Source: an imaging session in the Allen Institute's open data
# Inhibition changes hands in the visual cortex of a novice mouse

For an hour, a mouse at the first stage of learning its task sat in front of stationary stripes. It fidgeted, took a few steps and sometimes tried the water spout. In its primary visual cortex, two groups of inhibitory neurons took turns. A deeper group was active when the mouse stepped forward. A shallower group, which included a third of the cells recorded nearest the surface, took over during long pauses. When the shallow group led, most of the inhibitory population tended to pulse together, in brief bouts, just under four times a second.

One might expect a sudden visual event to push this circuit toward its active, moving condition. After a short burst, it did the opposite. A change of the stripes usually suppressed the deep group for seconds, and on average nearly doubled the power of the rhythm. Throughout, the interneurons kept an almost faultless record of which pattern was on the screen, although the mouse made little use of it.

## The circuit and the experiment

Cortical inhibition is known to be divided among several classes of cell. Parvalbumin cells inhibit the bodies of excitatory neurons. Somatostatin cells inhibit their dendrites, sending axons up into layer 1, the thin outermost layer. VIP cells mainly inhibit other interneurons. Layer 1 has its own residents, among them neurogliaform cells, which deliver slow inhibition to the same dendrites. Which interneurons are active therefore determines which part of an excitatory neuron is restrained.

This mouse, a male of about four and a half months, expressed the calcium indicator jGCaMP8s in inhibitory neurons of all classes. Two-photon imaging followed 525 cell bodies at 10.6 frames per second. They lay in eight stacked planes, each 400 µm wide, from 36 to 300 µm deep, spanning layer 1 and layer 2/3. No cell's class was identified, so every class assignment below is a guess. Percentage changes in activity refer to fluorescence relative to a cell's baseline.

The session belonged to the first training stage of a change-detection task (Garrett and colleagues, eLife, 2020). A static grating stayed on the screen and rotated abruptly by 90°, typically every nine seconds, 348 times in all. A lick within a second earned water, and a premature lick postponed the change. The mouse earned water on only 20 of 317 opportunities (6%). That was not reliably better than its licking at sham moments when nothing changed (1 of 48). Changes did set the wheel moving slightly more often than chance (29% against 20%).

The other 31 changes came with a free drop, and the mouse licked within about 1.5 seconds every time. It almost never ran, but it shuffled the wheel forward about 13% of the time.

## 1. Two groups of interneurons take turns

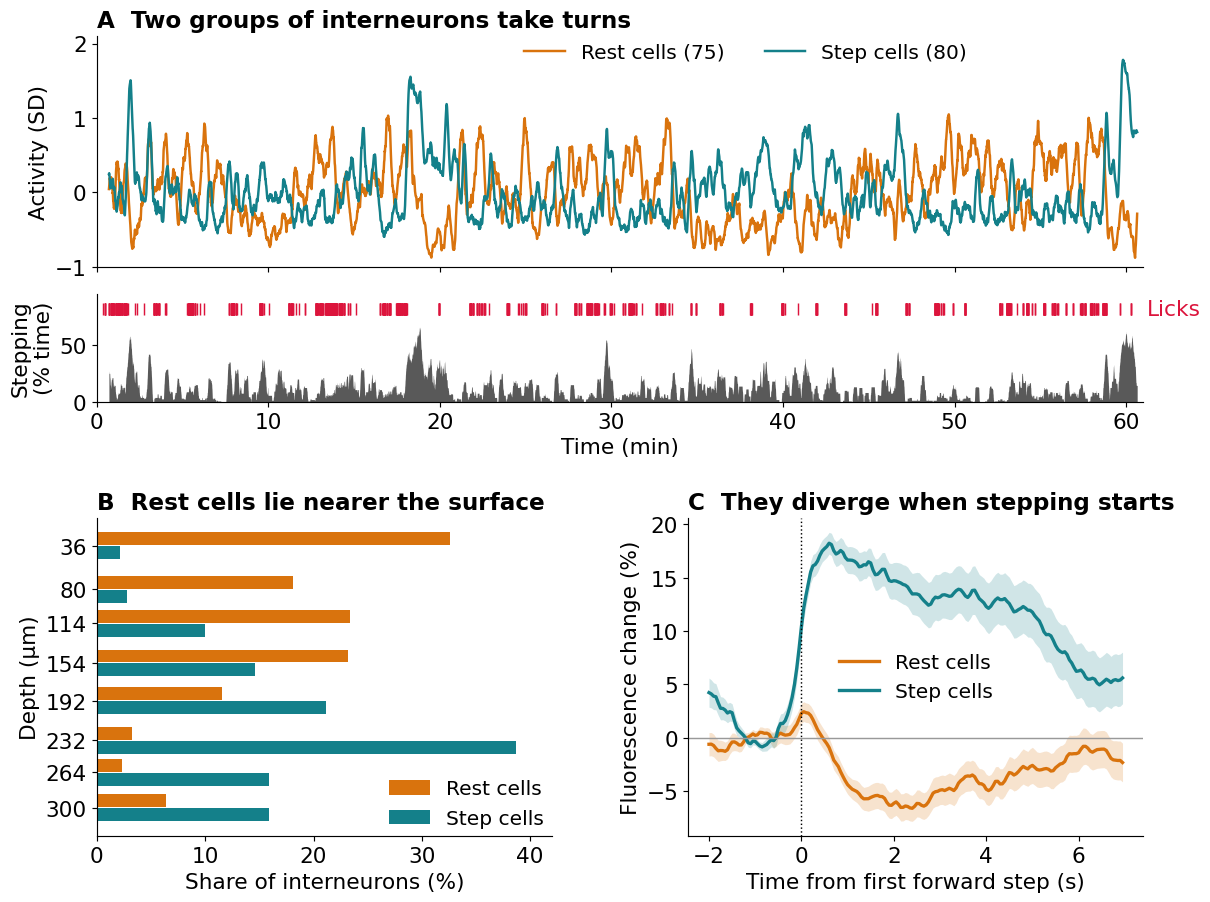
*The two groups across the hour (A), by depth (B) and around 82 bouts of forward stepping (C). SD is a cell's standard deviation over the session. Shading in all figures is the standard error.*

The strongest pattern in the population was a common rise and fall, which accounted for 31% of the variation left after average visual responses were set aside. The second, at 13%, set some cells against others. At one end were 75 cells that I call rest cells, and at the other 80 step cells. These are the extremes of a continuum, but each cell kept its place on it: positions in the first and second half-hours correlated at 0.97.

Rest cells had a median depth of 114 µm and step cells 232 µm, although both occurred at every depth. In the layer 1 plane at 36 µm, 15 of 46 cells were rest cells and one was a step cell. At 232 µm the counts were 2 and 24 out of 62.

About two seconds into a bout of stepping, step cells had risen by 14% and rest cells had fallen by 6%. Falling was the exception: over 90% of the 370 cells in neither group were more active during stepping than in stillness. So were at least half of all cells at 36 µm.

Rest cells did not rebound when stepping stopped. They led in only 29% of still moments within five seconds of a step, but in 88% of those 20–40 seconds after the last one. One group could lead for minutes.

Averaged over ten seconds, the two groups' activity correlated at −0.43. The opposition persisted while the wheel was still, and among cells in the same plane. It was −0.57 in one half-hour but only −0.19 in the other when the groups were chosen from the opposite half. It was near zero before removing the glow of the surrounding mesh of fibres, the neuropil, which both groups share. Yet the fall early in a bout was not created by that correction: uncorrected rest cells dimmed by 2.4% while their surroundings stayed level.

Other work suggests a mechanism. Locomotion increases the responses of somatostatin cells to large stimuli (Dipoppa and colleagues, Neuron, 2018). It also activates VIP cells, which strong gratings suppress (Millman and colleagues, eLife, 2020). Step cells may include both: in the two 20-second periods without a grating, 33 were quieter both times and 29 more active both times. In auditory cortex, somatostatin cells tightly control the sensory responses of layer 1 interneurons (Abs and colleagues, Neuron, 2018). My guess is that many rest cells are neurogliaform cells escaping such inhibition. If so, the dendrites in layer 1 pass back and forth between two sources of inhibition.

## 2. A 3.7 Hz rhythm strengthens when rest cells lead

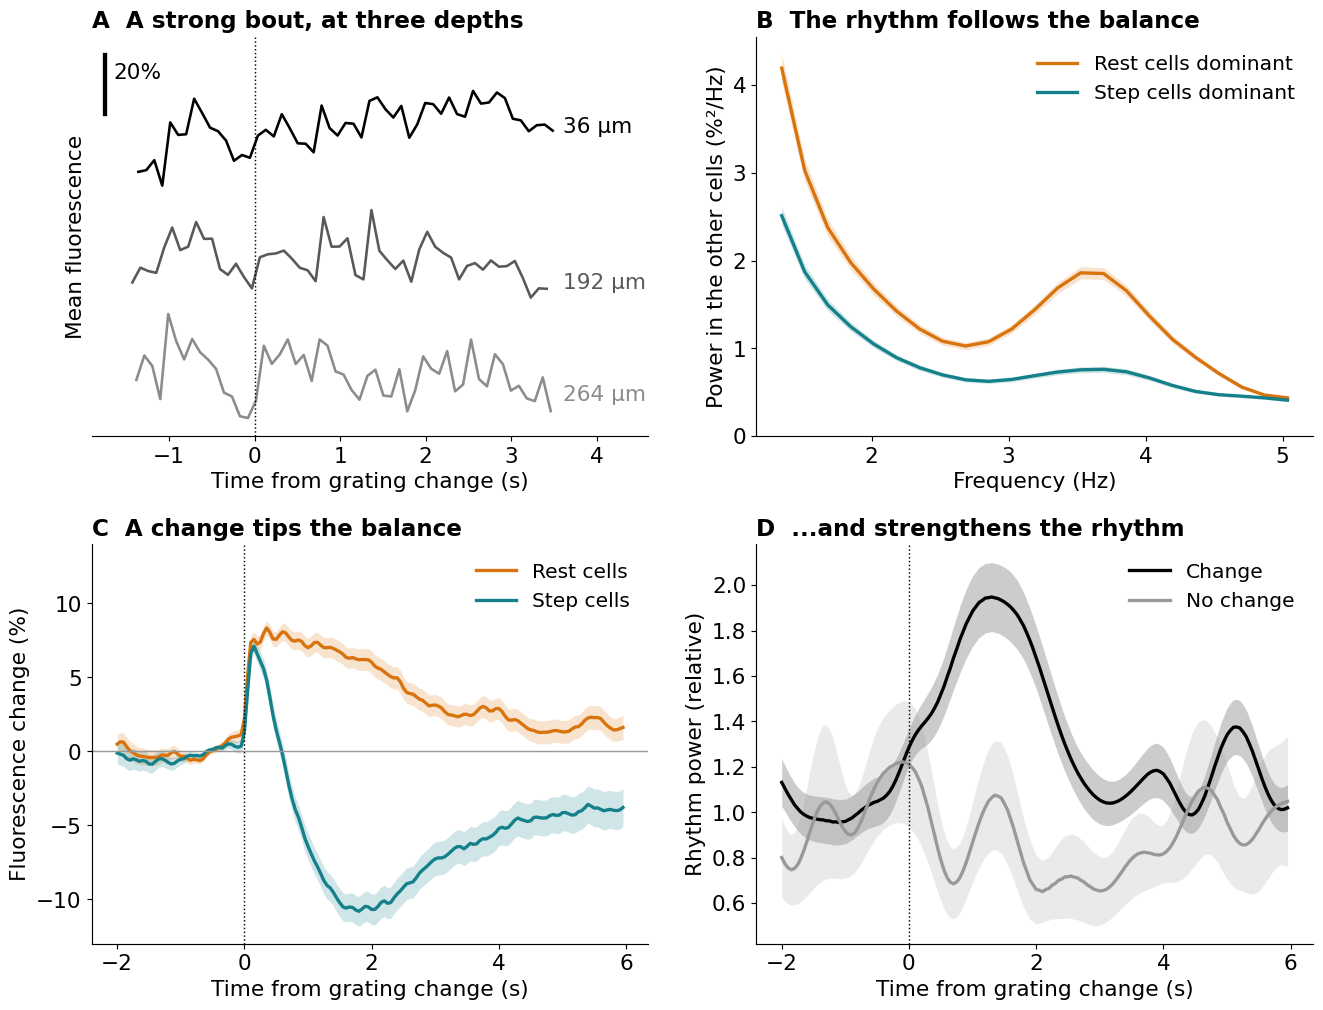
*A selected strong bout of the rhythm (A), its dependence on which group leads (B), and the aftermath of 297 unrewarded grating changes (C, D).*

The population carried an intermittent rhythm that peaked at 3.7 Hz. Of the 525 cells, 481 (92%) were measurably locked to it, and 99% of those rose on the same half of the cycle. The eight depths kept time to within about 12 milliseconds. Locking was modest in any one cell, and stronger in rest cells than in step cells: 0.23 against 0.10, on a scale where 1 is perfect.

The rhythm followed the slow swings of the balance, the lead of rest cells over step cells. Its strength in the cells belonging to neither group correlated with the balance at 0.77 over half-minute stretches, but only at 0.4 from second to second. Its power was 2.7 times greater in the third of moments most dominated by rest cells than in the opposite third. Stepping cut the power to a third of its level in stillness. Even among moments with a motionless wheel, however, the balance made a 2.4-fold difference.

Tissue movement is an unlikely source, although breathing went unrecorded. The rhythm weakened when the animal moved, and cells brightened together, whereas a shift of focus should brighten some and dim others. Timing across planes fitted a true rhythm near this frequency rather than a faster heartbeat sampled too slowly. Relative to its brightness, the neuropil pulsed as strongly as a typical cell, though less than rest cells. Three-quarters of cells still followed the beat with its signal fully discounted.

Electrical recordings have found a 3–5 Hz oscillation in mouse visual cortex (Einstein and colleagues, Journal of Neuroscience, 2017) and tied it to the loop between thalamus and cortex (Nestvogel and McCormick, Neuron, 2022). This is probably the same rhythm, arriving as shared excitation that recruits most interneurons. Bugeon and colleagues (Nature, 2022) found that interneuron subtypes favoured by running are less locked to resting oscillations, as here. They also found that one putative neurogliaform subtype is most active in the oscillating state, although another prefers running. The first is a candidate for the rest cells, along with the parvalbumin basket cells that behaved likewise in their study.

## 3. A visual change tips the circuit toward its resting pattern

The first response to a change was nearly universal. Within 0.7 seconds, 447 cells (85%) increased their activity and 15 decreased it, for an average rise of 7%. The response began within about one imaging frame and did not weaken over the hour. No cell responded reliably at sham moments.

Then the two groups parted. Step cells peaked at about 0.1 seconds, fell below their starting level on three-quarters of trials, and reached a trough near 1.8 seconds. Between 1.2 and 2.4 seconds they averaged 10% below their earlier level, and 62 of the 80 were reliably suppressed. Rest cells stayed 6% up, with 69 of 75 reliably raised and none suppressed. Over about the same interval the power of the rhythm rose 1.8-fold, against no increase at sham moments.

All four gratings drove the groups apart, though the gain in the rhythm ranged from 2.5-fold down to an unreliable 1.2-fold. The mouse did not produce these effects by freezing, since stepping did not decline after a change. On 105 changes with the wheel still throughout, the groups diverged just as clearly and the rhythm's power rose 2.1-fold. Equally still periods without a change showed a smaller rise in rest cells, almost no fall in step cells and no gain in the rhythm.

Visual stimuli are known to trigger the 3–5 Hz oscillation. One possibility is that the volley from a change sets the thalamocortical loop ringing. The pauses between beats would deprive step cells of steady drive, while the synchronous bursts would favour rest cells. The causal order could equally be reversed, with the withdrawal of step-cell inhibition permitting the rhythm.

## 4. Deep interneurons keep reporting a motionless picture

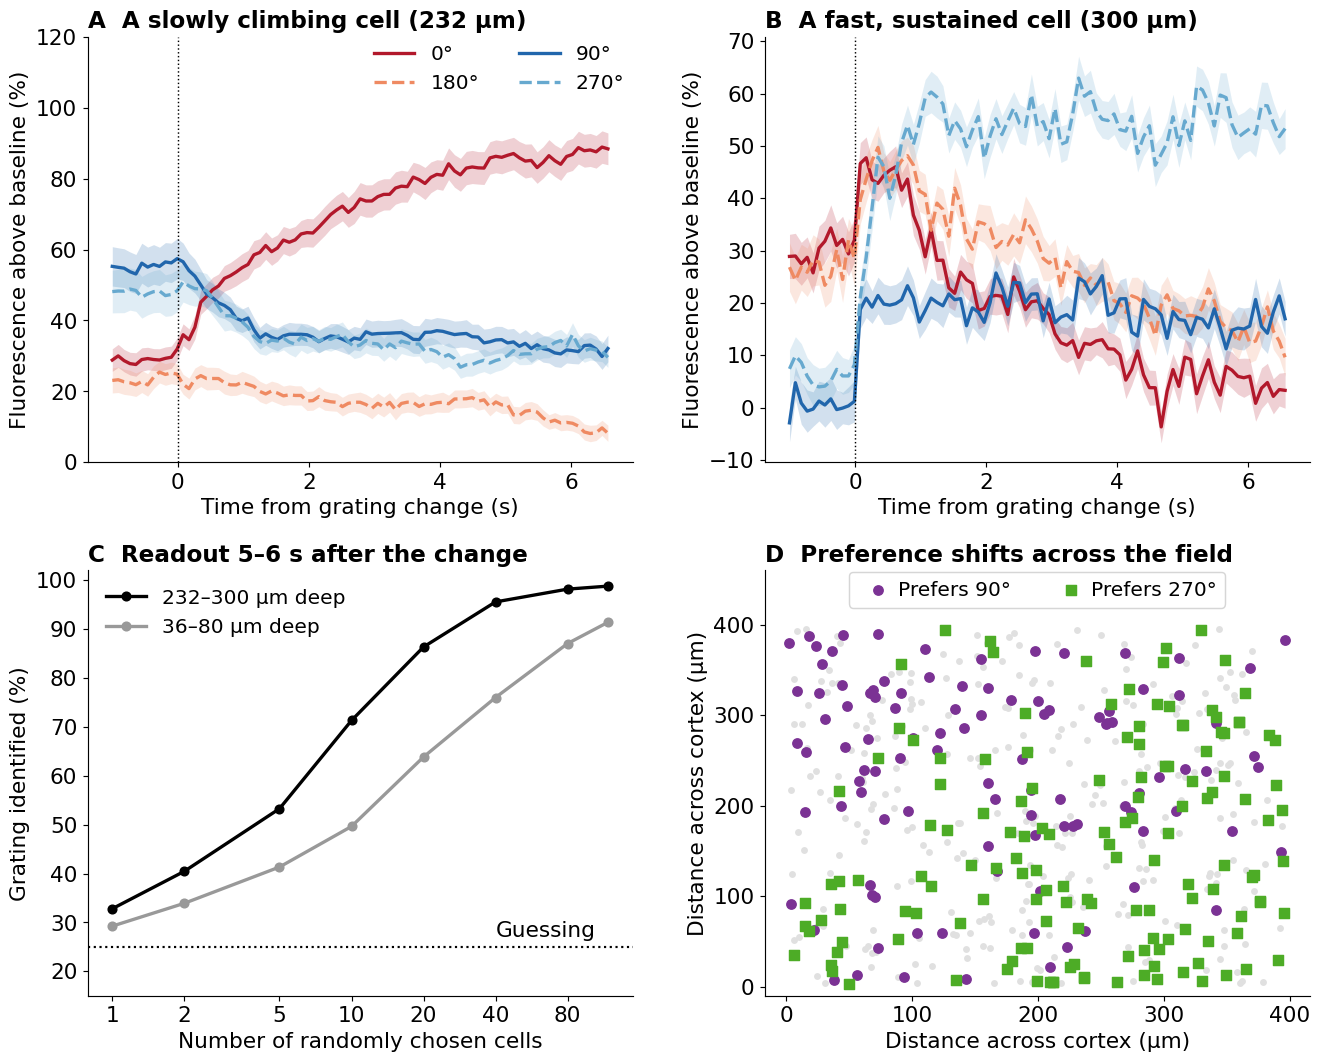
*Two strongly selective cells (A, B); their levels before time zero reflect the preceding grating. Readout accuracy against cell number (C). Preferences seen from above with all depths overlaid (D); grey cells had no reliable preference.*

The common burst faded, but the differences between gratings remained. Between 4 and 6.5 seconds after a change, the identity of the grating explained more than a fifth of the trial-to-trial variation in 101 cells. These made up 31% of cells at 232–300 µm and 11% of those at 36–80 µm. Few were step cells.

One second of population activity, taken five seconds after the change, identified which of the four gratings was present on 345 of 348 trials withheld from training the readout. Guessing gives 25%. When a grating happened to stay up for 15 seconds, the same readout was still right on 48 of 49 occasions. Accuracy remained at 99% when each cell's neuropil signal was fully discounted. It was already 96% within 0.7 seconds of the change, in time to guide a lick.

Few cells were needed at five seconds. Ten randomly chosen deep cells gave 71% accuracy, twenty gave 86% and forty about 95%. The same numbers of superficial cells gave 50%, 64% and 76%.

Some cells climbed for seconds, and in fluorescence the gratings grew more distinct with time. Part of that growth is probably accumulating calcium, because estimated firing was most distinctive in the first second and then held at roughly two-thirds of that level. Selectivity was about equally strong whichever group was leading, so the change of state left the stimulus code largely intact.

The likely source is sustained input from nearby excitatory cells and, at depth, from the thalamic pathway. Unmeasured eye movements could keep refreshing it.

## 5. The cells distinguish gratings with the same orientation

The four gratings were set at 0°, 90°, 180° and 270°. A static grating turned through 180° has the same orientation, and should differ only in where its light and dark bars fall. Cells signalling orientation alone would treat the four as two.

Instead, 330 cells (63%) distinguished the members of at least one such pair in their sustained activity. Across the population, gratings of the same orientation were as far apart as perpendicular ones, at 0.36 and 0.35 standard deviations per cell.

For one pair, preference varied systematically across the cortex. In the quarter of cells toward one corner of the field, 44 of 53 selective cells preferred 90° to 270°. In the opposite quarter, some 300 µm away, only 11 of 70 did. The gradient ran in roughly the same direction in all eight planes. It was clearer still in the neuropil, but it also held among the brightest cell bodies, which are least contaminated. The 0° and 180° pair showed no such overall gradient.

Interneurons are generally thought to pool many neighbouring excitatory cells. Pooling blurs orientation, because neighbours in mouse cortex prefer different angles. It preserves position, because neighbours view the same part of the screen. The gradient may therefore be the imprint of the bars on the cortical map of visual space, with inhibition set locally by whether a patch faces light, dark or an edge. Neither the exact images nor receptive fields were available to test this.

## 6. The burst before a lick accompanies a body movement

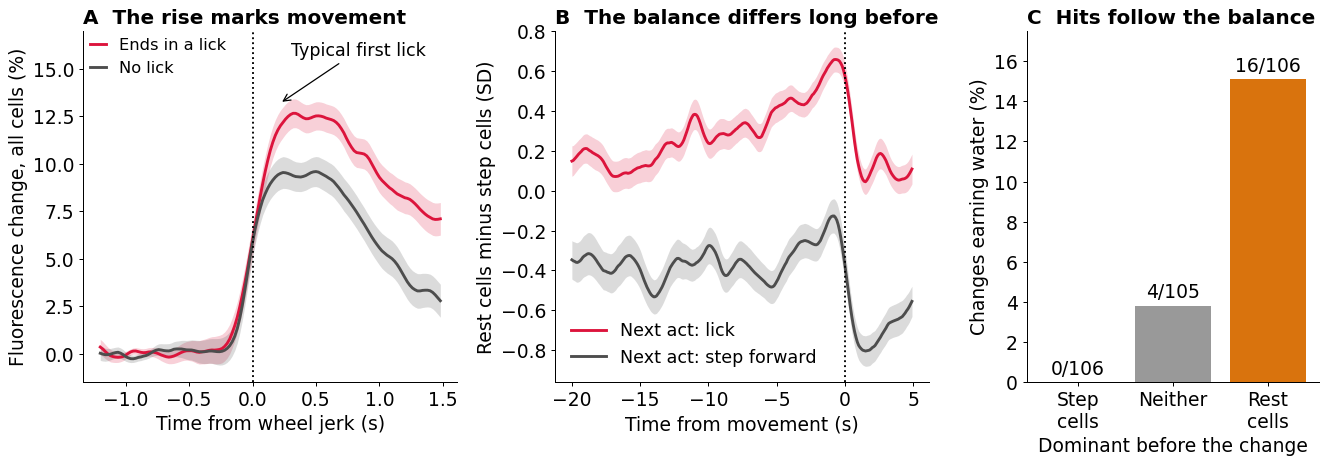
*All cells around wheel jerks with and without a lick (A). The balance before two kinds of action (B). Earned rewards, with trials divided into thirds by the preceding balance (C).*

Before 99 spontaneous bouts of licking, well away from any grating change, 360 cells (69%) were already more active. The population was halfway to its peak about 0.2 seconds before the tongue reached the spout. That could be mistaken for a decision signal.

The wheel offers a plainer account. In 98 of the 99 bouts the mouse jerked it backward, presumably bracing to reach the spout. Such jerks typically led the lick by about 0.2 seconds. The neural rise began only one or two imaging frames before the jerk, and was half complete as the wheel started to turn. Jerks without any lick came with a rise about a quarter smaller in nearly the same cells, the two patterns correlating at 0.91.

This burst therefore probably reflects a general movement or arousal signal, or the visual consequences of moving. It was at least as large as the visual response, and reached 453 cells.

Only about 3% of cells showed neither a detectable early response to changes nor a sustained preference among gratings, and nearly all of those responded to movement. Cells too quiet to be detected would be missing from this count.

## 7. Rest cells lead before the mouse licks

The slow balance carried a much earlier sign of what the mouse would do. Rest cells tended to lead before movements that ended in a lick, and step cells before forward steps. One second ahead, the balance ranked a lick and a step correctly in 77% of pairings, where chance is 50%. Ten seconds ahead it still managed 74%. Twenty random cells did about as well as the balance at one second, while the population's average activity was a poor guide.

The few successes followed the same rule. Sixteen of the 20 earned rewards came in the third of trials when rest cells led most strongly, and none came in the third when step cells did. The rhythm itself was a weaker sign, with about half the rewards in its strongest third. In this mouse the resting pattern cannot simply be read as disengagement.

Nor does it imply better seeing. Spontaneous licking was also three to four times more frequent when rest cells led, and the initial visual response was unrelated to the preceding balance. Moreover, the animal's recent history of licking, reward and stepping predicted lick versus step better than the balance did, at 93%. Adding the balance did not improve that figure, although it did help to predict the 20 rewards.

The interneurons may reflect a brain-wide alternation between sitting at the spout and shuffling restlessly. Acetylcholine is a plausible messenger, because interneuron subtypes with opposite state preferences carry different receptors for it (Bugeon and colleagues, 2022). Nothing here shows that visual cortex chooses the action.

## What this hour establishes

In this one animal, inhibition carried three kinds of signal at once. A brief, widespread burst marked that something had happened, on the screen or in the body. A slower exchange between a shallower and a deeper group tracked behavioural state and the 3.7 Hz rhythm. A sustained pattern, strongest at depth, specified the picture. The mouse's poor performance was evidently not due to a lack of stimulus information in this part of cortex.

Without pupil measurements, arousal cannot be separated from posture or eye position. A single session also cannot say whether the swing toward the rhythmic state after a change belongs to the novice. If it does, the suppression of step cells and the burst of rhythm should shrink as the mouse learns that a change means water.

